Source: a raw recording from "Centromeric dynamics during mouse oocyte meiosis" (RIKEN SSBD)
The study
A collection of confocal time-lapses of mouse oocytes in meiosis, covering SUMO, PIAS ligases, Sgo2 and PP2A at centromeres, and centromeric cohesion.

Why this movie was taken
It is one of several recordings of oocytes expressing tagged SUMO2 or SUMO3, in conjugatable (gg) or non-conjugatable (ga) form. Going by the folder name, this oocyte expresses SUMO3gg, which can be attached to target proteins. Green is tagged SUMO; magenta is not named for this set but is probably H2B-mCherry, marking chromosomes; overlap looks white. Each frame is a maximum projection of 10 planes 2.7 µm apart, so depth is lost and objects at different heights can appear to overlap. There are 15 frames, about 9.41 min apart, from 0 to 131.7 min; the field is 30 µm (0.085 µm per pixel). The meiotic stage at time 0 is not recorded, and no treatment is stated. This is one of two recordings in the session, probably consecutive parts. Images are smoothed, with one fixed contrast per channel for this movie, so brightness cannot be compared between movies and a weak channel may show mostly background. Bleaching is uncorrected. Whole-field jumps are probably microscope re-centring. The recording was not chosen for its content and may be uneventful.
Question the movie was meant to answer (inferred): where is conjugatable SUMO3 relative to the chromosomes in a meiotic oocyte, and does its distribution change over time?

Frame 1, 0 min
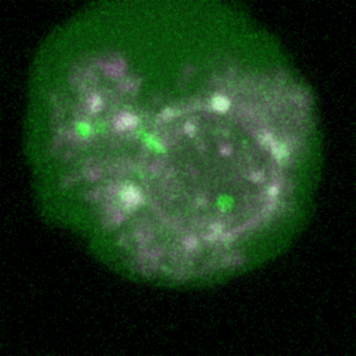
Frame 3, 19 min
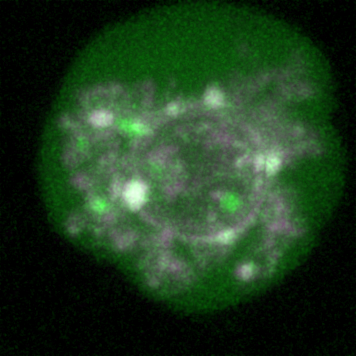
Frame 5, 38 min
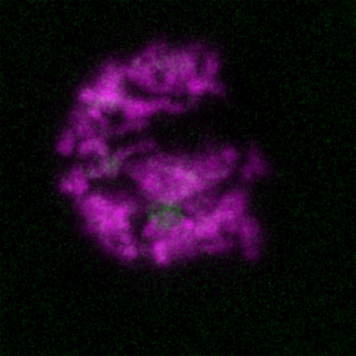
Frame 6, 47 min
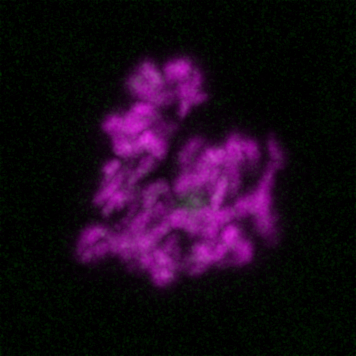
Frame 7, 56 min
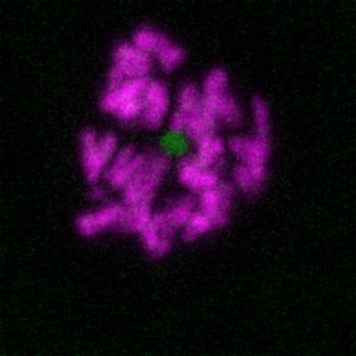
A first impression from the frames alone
The nuclear SUMO3 pool nearly halves and the H2B-poor bodies vanish while the nuclear boundary still holds. Seen: between 19 and 28 min the nucleoplasmic SUMO3 dims strongly and the rod and round bodies disappear. A sharp nuclear edge is still present at 28 min and is lost only by 38 min. The notes measured unchanged total H2B, so a depth shift or general signal loss is unlikely. Inference: pores loosen and free SUMO3 leaks out before visible breakdown. Complete loss of dense bodies within one interval is more than a halved pool predicts, so deconjugation or dissolution of the bodies may be a separate early step of meiotic resumption.

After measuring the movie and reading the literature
Nuclear SUMO and its bodies fade before breakdown
In one mouse egg cell restarting meiosis, tagged SUMO3 in the nucleus fell by about half and its compact chromatin-poor bodies disappeared within one 9-minute step while the nucleus still had a sharp edge; why this happened, and in what order, is not settled.

An oocyte resuming meiosis dismantles its large nucleus, the germinal vesicle. In 1 of 1 main oocyte, one frame catches it midway. Between 19 and 28 min SUMO3 in the vesicle falls by 47% on average, and by 36% in chromatin-poor nucleoplasm. H2B is unchanged and the outline stays sharp; by 38 min the vesicle has emptied. Three compact H2B-poor bodies are present in each of frames 1-3 and only a trace remains at 28 min. Halving the earlier frame in software leaves four peaks detectable. The observation stands.

The cause does not. No inert tracer, pore marker or deconjugation readout exists, and the one leakage test possible here failed: cytoplasm did not brighten at 28 min, though some rise was expected if half the pool had left. Clipping of dim pixels or a change in depth may hide it. Leakage remains likeliest because another oocyte, with non-conjugatable SUMO3, was caught with most nuclear signal gone, the outline visible and a brighter cytoplasm. Dimming with a visible outline thus occurs in 2 of 5 oocytes seen breaking down, with cytoplasmic rise in 1 of those 2. This fits the known first phase of breakdown, described in starfish and other cells (PMC7028370), and is ordinary.

Whether bodies dissolve as a separate step is open. Among three other conjugatable oocytes, one SUMO2 oocyte (L23) lost two of three bodies before its pool fell, another (L21) only dimmed, and a SUMO3 oocyte (L17) kept a bright body to its last intact frame. The brighter nucleoplasm in L23 looked like release from bodies, but nucleoplasm brightens in the last intact frame of all four other oocytes, including two without body loss. I therefore do not use it. In the main movie pool and bodies fall in the same interval, so their order is unseen.

Maximum projection could hide a small body between planes or relabel one lying over chromatin. It is an unlikely account of three losses in the main oocyte but a real concern for L23. Sampling every 9.4 min prevents finer ordering.

The green body after breakdown lies in an H2B hole and is probably the nucleolar remnant; SUMO in oocyte nucleoli is published (PMC9194678).

The source paper was not accessible, only its record. What is left as new is narrow: loss of compact SUMO bodies around the time the mouse oocyte nucleus becomes leaky, complete before outline loss in 1 of 4 conjugatable oocytes.

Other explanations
A. Depth change or attenuation of green only. For: flat cytoplasm at frame 4; the GV moved in the field. Against: unchanged H2B, equal or sharper edge, uneven regional loss (-36% to -49%), body loss beyond uniform scaling. About 15%.

B. Projection or sampling hid the bodies. The stack spans about 27 µm and the GV about 26 µm, so a plane gap or a cut-off cap could hide a small body; three at once is less likely. Overlap with chromatin in the projection can also relabel a body as H2B-rich, and this applies more to L23, where the GV moved between frames. About 10% for the main movie, about 25% for L23.

C. One step: bodies dissolve because free SUMO falls during leakage. Fits the main movie alone and is not excluded; the relation need not be linear. L23 argues against it, L17 and L21 do not. About 35%.

D. SUMO degradation or quenching in the nucleus. Explains the flat cytoplasm at frame 4; does not explain the later rise by frame 5. About 10%.

E. Bleaching. Flat frames 1-3, then one step; under 2%.

F. Deconjugation by SENPs or kinase control: possible cause of body loss, untested.

A, D and E rival the pool loss; B, C and F concern the bodies, so the figures do not sum to one.

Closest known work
Nearest opened: PMC7028370. It states that in all species examined in detail breakdown begins with partial permeabilisation through pore disassembly, with proteins and small dextrans leaking while the envelope looks intact, then sudden rupture. Same: nuclear cargo falls before the outline is lost. Differs: starfish, dextrans, second-scale imaging, no SUMO or bodies. Left as new: only the loss of compact SUMO bodies at that stage in a mouse oocyte, one oocyte.

PMC9194678 (opened in passages): mouse oocyte SUMO in nucleolus and peri-centromeric heterochromatin; PML and SUMO around chromosomes during and after resumption. No time-lapse order of pool, body and envelope loss in the passages read.

PMC9424315 (opened in passages): droplet condensates in mouse oocyte nuclei during growth; dissolution before breakdown not found in the passages read.

PMC4616058 (not opened, abstract): silencing SENP3 compromises GV breakdown; no bodies mentioned.

PMC10355831 (not opened, abstract): stepwise pore disassembly in C. elegans.

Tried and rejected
Perinuclear leak gradient in main frame 4: not found; shells 0-7 µm outside match frames 1-3. A near-versus-far measure did show an excess in SUMO3ga frame 4 (2.74 against 1.58).

Body loss by uniform dimming: rejected by scaling frame 3 to 0.65x and 0.5x.

Reappearance of old bodies at 38-56 min: unlikely; that body lies in an H2B hole, and L17, L21 and L10 show a nucleolus-sized disc retaining SUMO after the GV empties.

Rising nucleoplasm in L23 as proof of release from bodies: rejected, because L17 and L10 brighten too without body loss.

Bodies as conjugation-dependent: SUMO3ga L10 gave only low-contrast H2B-poor peaks (about 40 on a background above 100); one oocyte with different display scaling, so not claimed.

L14 left the field from frame 4. L17 and L21 pass from intact to emptied in one interval and do not resolve leak against outline loss. Three listed movies beyond the main one, L13 and L9 of session 1, were not all available within the five-movie limit: the two 112-frame recordings were not opened.

